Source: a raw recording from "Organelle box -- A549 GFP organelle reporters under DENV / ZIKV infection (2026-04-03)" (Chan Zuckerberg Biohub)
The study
Live A549 human lung adenocarcinoma cells, each well carrying one GFP-tagged organelle marker, were imaged in 3D every 6 h under dengue virus, Zika virus or no virus (two uninfected wells). This marker was filmed in 9 dengue fields (well C2), 9 Zika fields (D2) and 16 uninfected fields (A2, B2).

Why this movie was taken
It is one field of the dengue well, from a collection made to follow organelles over time with and without infection; it was not chosen for what it shows. Left: GFP-tagged NCLN, marking endoplasmic reticulum, as a maximum projection that may not span the cells' whole depth (gamma 0.7; brightest parts can saturate). Right: label-free phase, one plane. 0.352 µm per pixel; spinning-disk confocal. Four frames, at 0, 6, 12 and 18 h after the first; filming began a few hours after virus was added, dose not given. No channel reports which cells are infected. Cells can move, divide or detach unseen between frames. Bleaching, drift and focus are uncorrected. Fields of one well may overlap and are not independent replicates.

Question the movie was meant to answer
Do the ER marker's distribution and brightness, and the cells' shape and number, change over 18 h in the dengue-exposed well, and how does this compare with the Zika and uninfected wells?

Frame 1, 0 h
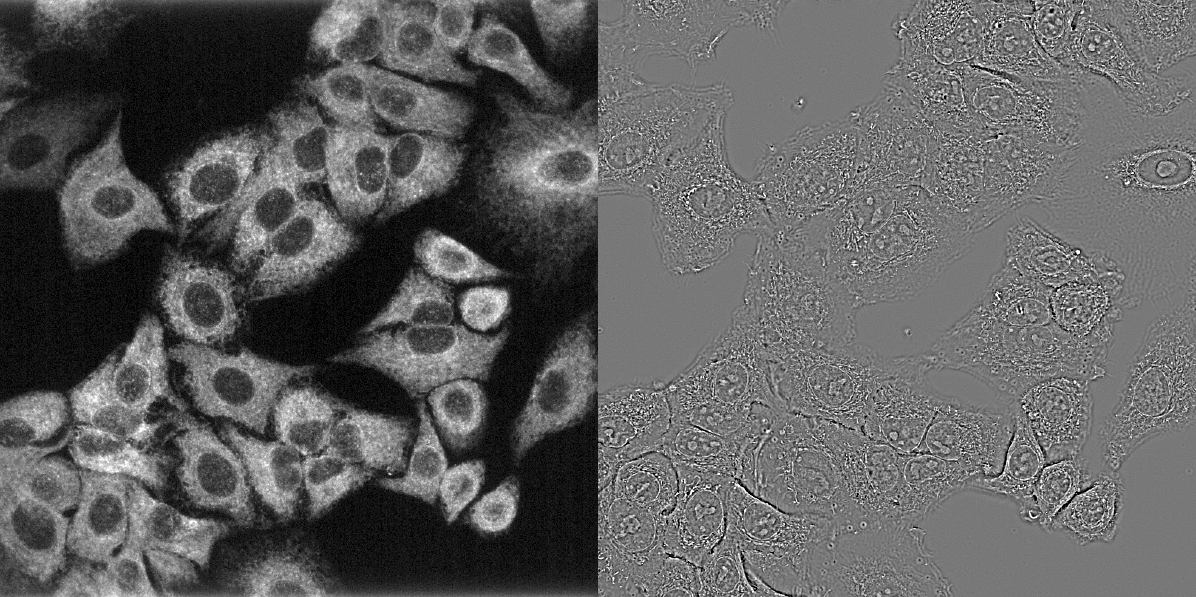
These A549 lung carcinoma cells carry GFP on nicalin (NCLN), an ER membrane protein that, in other work, partners with NOMO and TMEM147 at the translocon, where ribosomes insert multi-spanning membrane proteins. The ER is continuous with the nuclear envelope and spreads outward as sheets and tubules. Dengue depends on it: its RNA is translated there into a membrane-threaded polyprotein, its replication complexes sit in invaginated ER membrane, and new virions bud into the lumen. The experiment asks whether that use visibly reorganises the ER or harms the cells.

A few hours after virus was added, the ER still looks ordinary. NCLN fills the cytoplasm as a fine, grainy mesh, outlines many nuclei with a thin rim, is largely excluded from nuclear interiors and thins toward the cell edges. One very spread cell concentrates it around its nucleus, with a sparse reticulum beyond. Smaller, compact cells look brighter, probably because thicker cytoplasm stacks more ER into the projection, though tag expression may also vary. Phase shows mostly flat, attached cells in patches with open substrate between them, and nucleoli in many nuclei.

No consistent juxtanuclear ER mass or widespread rounding marks infection. Early infection could look just like this, so these cells may be infected or not.

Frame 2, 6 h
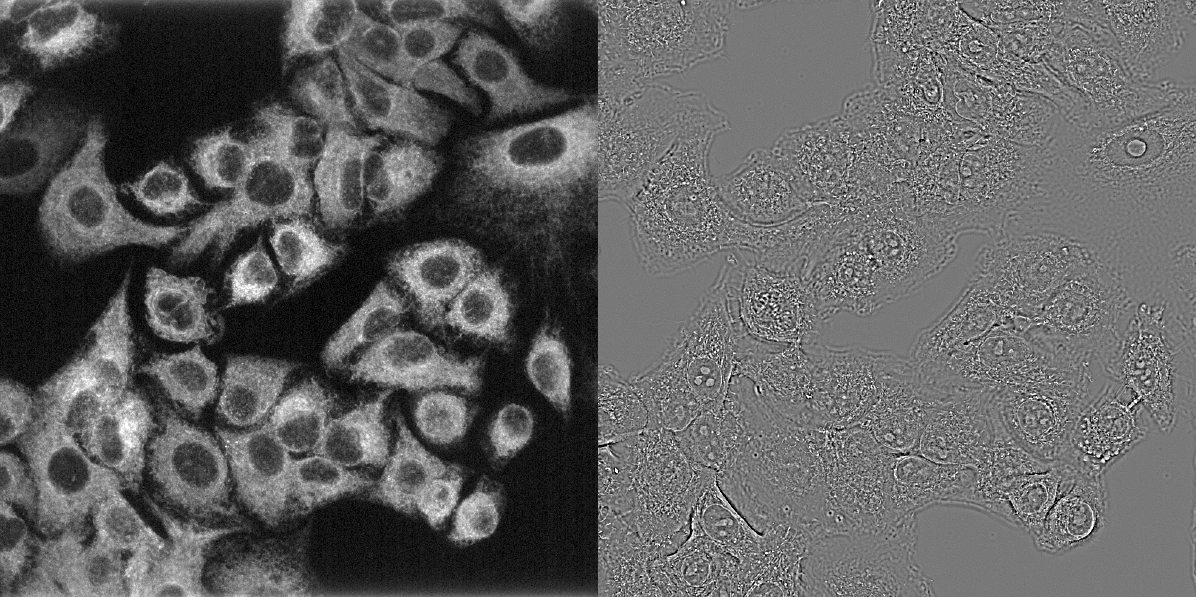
Over these six hours the cells mostly move, change shape and probably divide, and no shared ER reorganisation appears. Most keep a grainy NCLN mesh around a dark nucleus. Two compact, bright cells now sit side by side at the edge of the central gap, where a broader cell lay. At the right edge, an elongated, spread cell is replaced by two smaller, separate ones, while the very spread cell above it stays flat. Both changes fit division between frames, though contraction or migration is possible. Of the small cells beside the central gap, some now look broader, consistent with respreading.

One cell stands out: NCLN lines cross its nucleus and wrap around it, and its edge has become ruffled. The lines are probably nuclear-envelope folds or two closely apposed nuclei, perhaps after an abnormal division; stress or infection could also contribute.

Several cells hold denser ER on one side of the nucleus, but neighbours in the lower middle already did at 0 h, so it is weak evidence of dengue replication sites. Cells remain numerous and largely attached, arguing against widespread killing so far.

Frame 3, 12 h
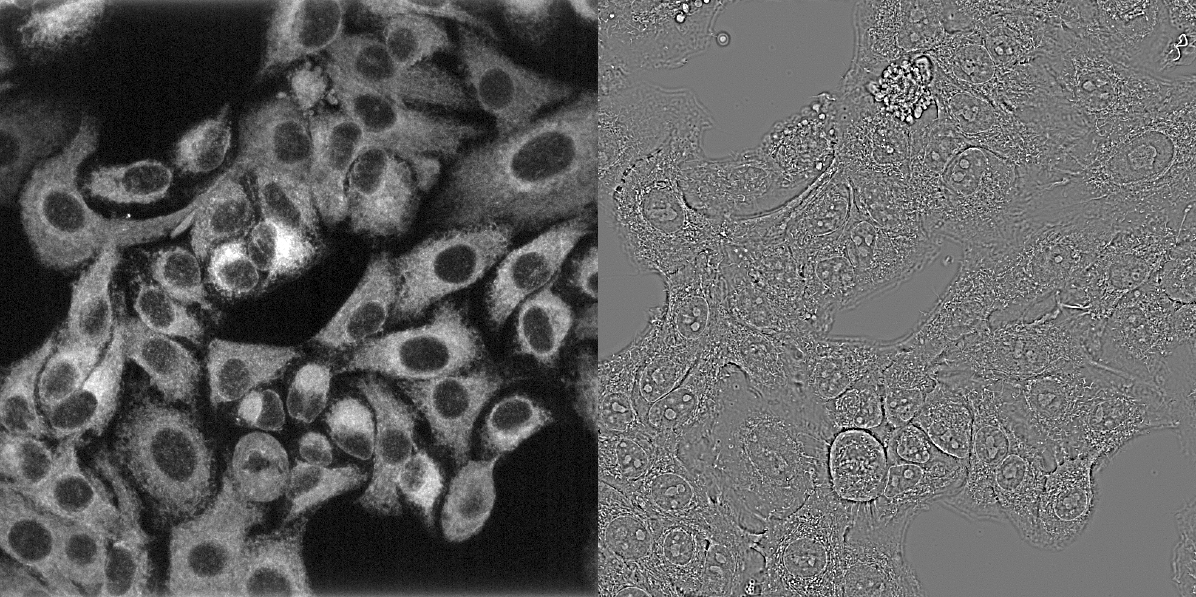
The field now diverges: most cells keep an ordinary NCLN mesh, but several in the lower middle have become small and compact, with ER packed into a dense cap on one side of the nucleus and only a thin rim around the rest. These caps are roughly twice as bright as typical ER and look smooth, without the usual grain. Two cells by the central gap, probably the earlier bright pair, also crowd their ER to one side, brightly but with more grain. In other work, Zika and dengue gather host ER into large perinuclear replication compartments (PMC10754076), so the caps could be viral. Recent division or retraction would also squeeze ER beside the nucleus, and no channel reports infection.

Division clearly remains plausible: one round cell among the compact ones has lost its clear nuclear rim while NCLN surrounds a dark irregular centre, as in mitosis. The cell with nuclear lines at 6 h seems replaced by two with single nuclei, which would fit division. However, one cell of the central pair now has a line across its nucleus too, so such lines may also be simple envelope folds.

In the upper patch, a cell has become a cluster of blebs in phase with a shrunken NCLN remnant, probably apoptosis. One death among many attached cells cannot be assigned to virus.

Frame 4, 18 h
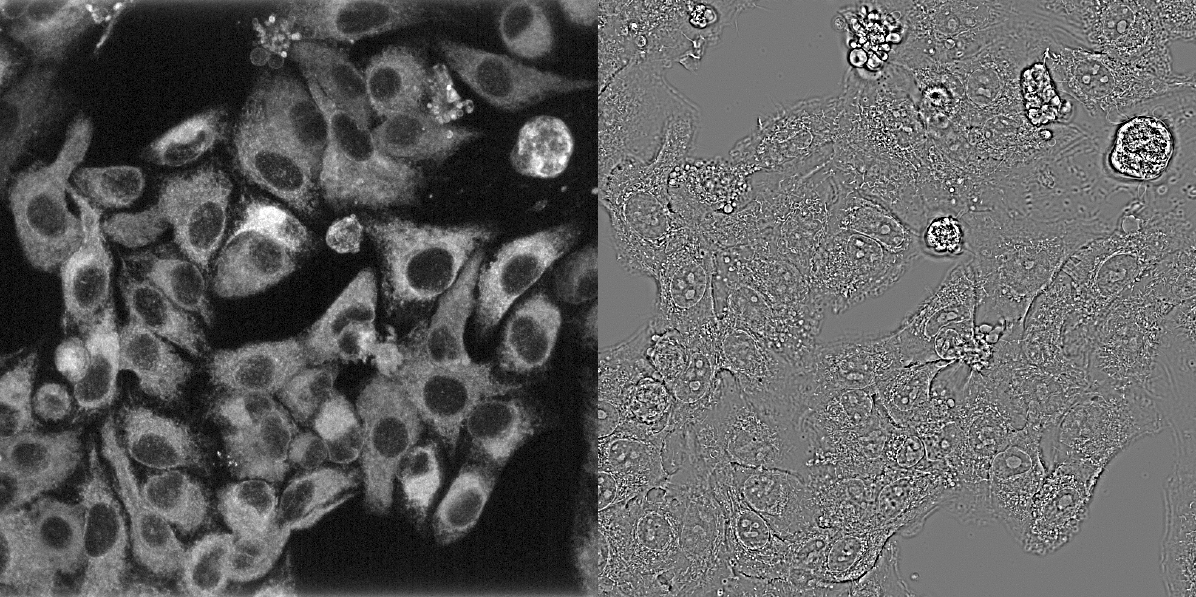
Cell death is now the main change: at least six cells are dead or dying, against one clear case at 12 h, while most neighbours stay attached with an ordinary NCLN mesh. The very spread cell on the right has probably rounded up, since a sphere sits in its place, with NCLN clumped around dark holes, coarse granular phase and scattered debris. Mitosis also rounds cells, but such patchy, vacuole-like ER fits dying better. A small shrunken cell has appeared by the central gap, and the upper patch holds two bleb clusters with NCLN in small rings, probably ER-containing apoptotic fragments. Below the central gap, another bleb cluster adjoins a cell whose nucleus is bent into a crescent around a rounded body, perhaps engulfed debris or an overlapping cell. Two rounded cells also appear at the left edge, one pressed against a neighbour's nucleus.

Several lower-middle cells keep their smooth ER caps, although their sharp, rounded phase borders have softened; one has loosened toward a mesh. Rounding alone therefore explains the caps less well, and persistent replication membranes become more plausible, though still unproven. One of the central pair also holds a very dense cap. In other work, such perinuclear ER compartments grow mainly after about 16 h of Zika infection (PMC10754076). Linking the caps or deaths to virus needs infection staining and uninfected controls.

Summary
NCLN sits in the ER membrane, which is continuous with the nuclear envelope and supplies both the cell's membrane-protein synthesis and the membranes on which dengue replicates. At 0 h, these A549 cells hold an ordinary grainy ER mesh around dark nuclei. By 6 h, they have moved and changed shape, and some have probably divided. One cell carries NCLN lines across its nucleus. At 12 h, several small, compact cells in the lower middle pack ER into a dense, smooth cap beside the nucleus, next to a round, probably mitotic cell, and a blebbing cell appears in the upper patch. By 18 h, several of these caps persist even as the cells' rounded borders soften, so rounding alone explains them less well. At least six cells now look dead or dying: bleb clusters, a shrunken cell and a large sphere with patchy ER. Most neighbours stay attached. The likeliest reading is continuing growth and division, with a minority of cells crowding their ER and a rising number dying; a viral cause is plausible but undemonstrated.

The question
This movie answers it partly. ER distribution changes in individual cells (caps at 12 and 18 h; fragments and clumps in dying cells at 18 h), but most cells keep the mesh seen at 0 h. Typical NCLN brightness does not rise: the median over cell-covered area falls about 15% in 18 h. It also falls in the five other fields checked (about 12–14% in a second dengue and a Zika field, 4–17% in three uninfected ones), so bleaching or thinning cells could explain it. Attached cells remain numerous, with no obvious net loss.

Death and caps may separate the conditions. Strongly refractile area in phase, mostly dying cells and debris but also some rounded cells, rises from about 80 to 2,000 µm² here, 110 to 960 µm² in the second dengue field and 0 to 820 µm² in the Zika field. Over the same 18 h, uninfected fields go from about 500 to 270, 70 to 270 and 400 to 0 µm². The size of these differences depends on the detection threshold. Smooth caps also appear in the second dengue and the Zika field, but I saw no convincing one in the three uninfected fields, judged by eye and not blinded. So few fields, from one dengue and one Zika well, suggest an effect of infection rather than establish it, and nothing separates dengue from Zika.

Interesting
1. Several lower-middle cells keep a smooth NCLN cap from 12 to 18 h, and one cell of the central pair holds an even brighter one. They resemble the perinuclear ER compartments in which Zika and dengue replicate in other work (PMC10754076), but could be thick, crowded cytoplasm. Confidence is moderate that the caps persist and low on cause. Stain for dengue NS3 or double-stranded RNA, and measure NCLN against a cytoplasmic volume marker in the 3D stacks.

2. The very spread cell's nucleus covers roughly 100–120 µm² at 0 h, 200 at 6 h and about 260–290 at 12 h, and a sphere with holes in its ER occupies its place at 18 h. ER lying over the nucleus may have hidden part of it at 0 h, and flattening could widen it. A polyploid cell may have entered a faulty mitosis, or it may be dying. Identity and rounding are fairly likely; the cause is uncertain. Image DNA and a caspase reporter every few minutes.

3. At 18 h, one nucleus bends around a rounded body beside a bleb cluster. The cell may have engulfed a dying neighbour, which could carry viral material inside; overlap or an internal vacuole is also possible. Confidence is low. Check the 3D stack, then label membranes, lysosomes and viral antigen.

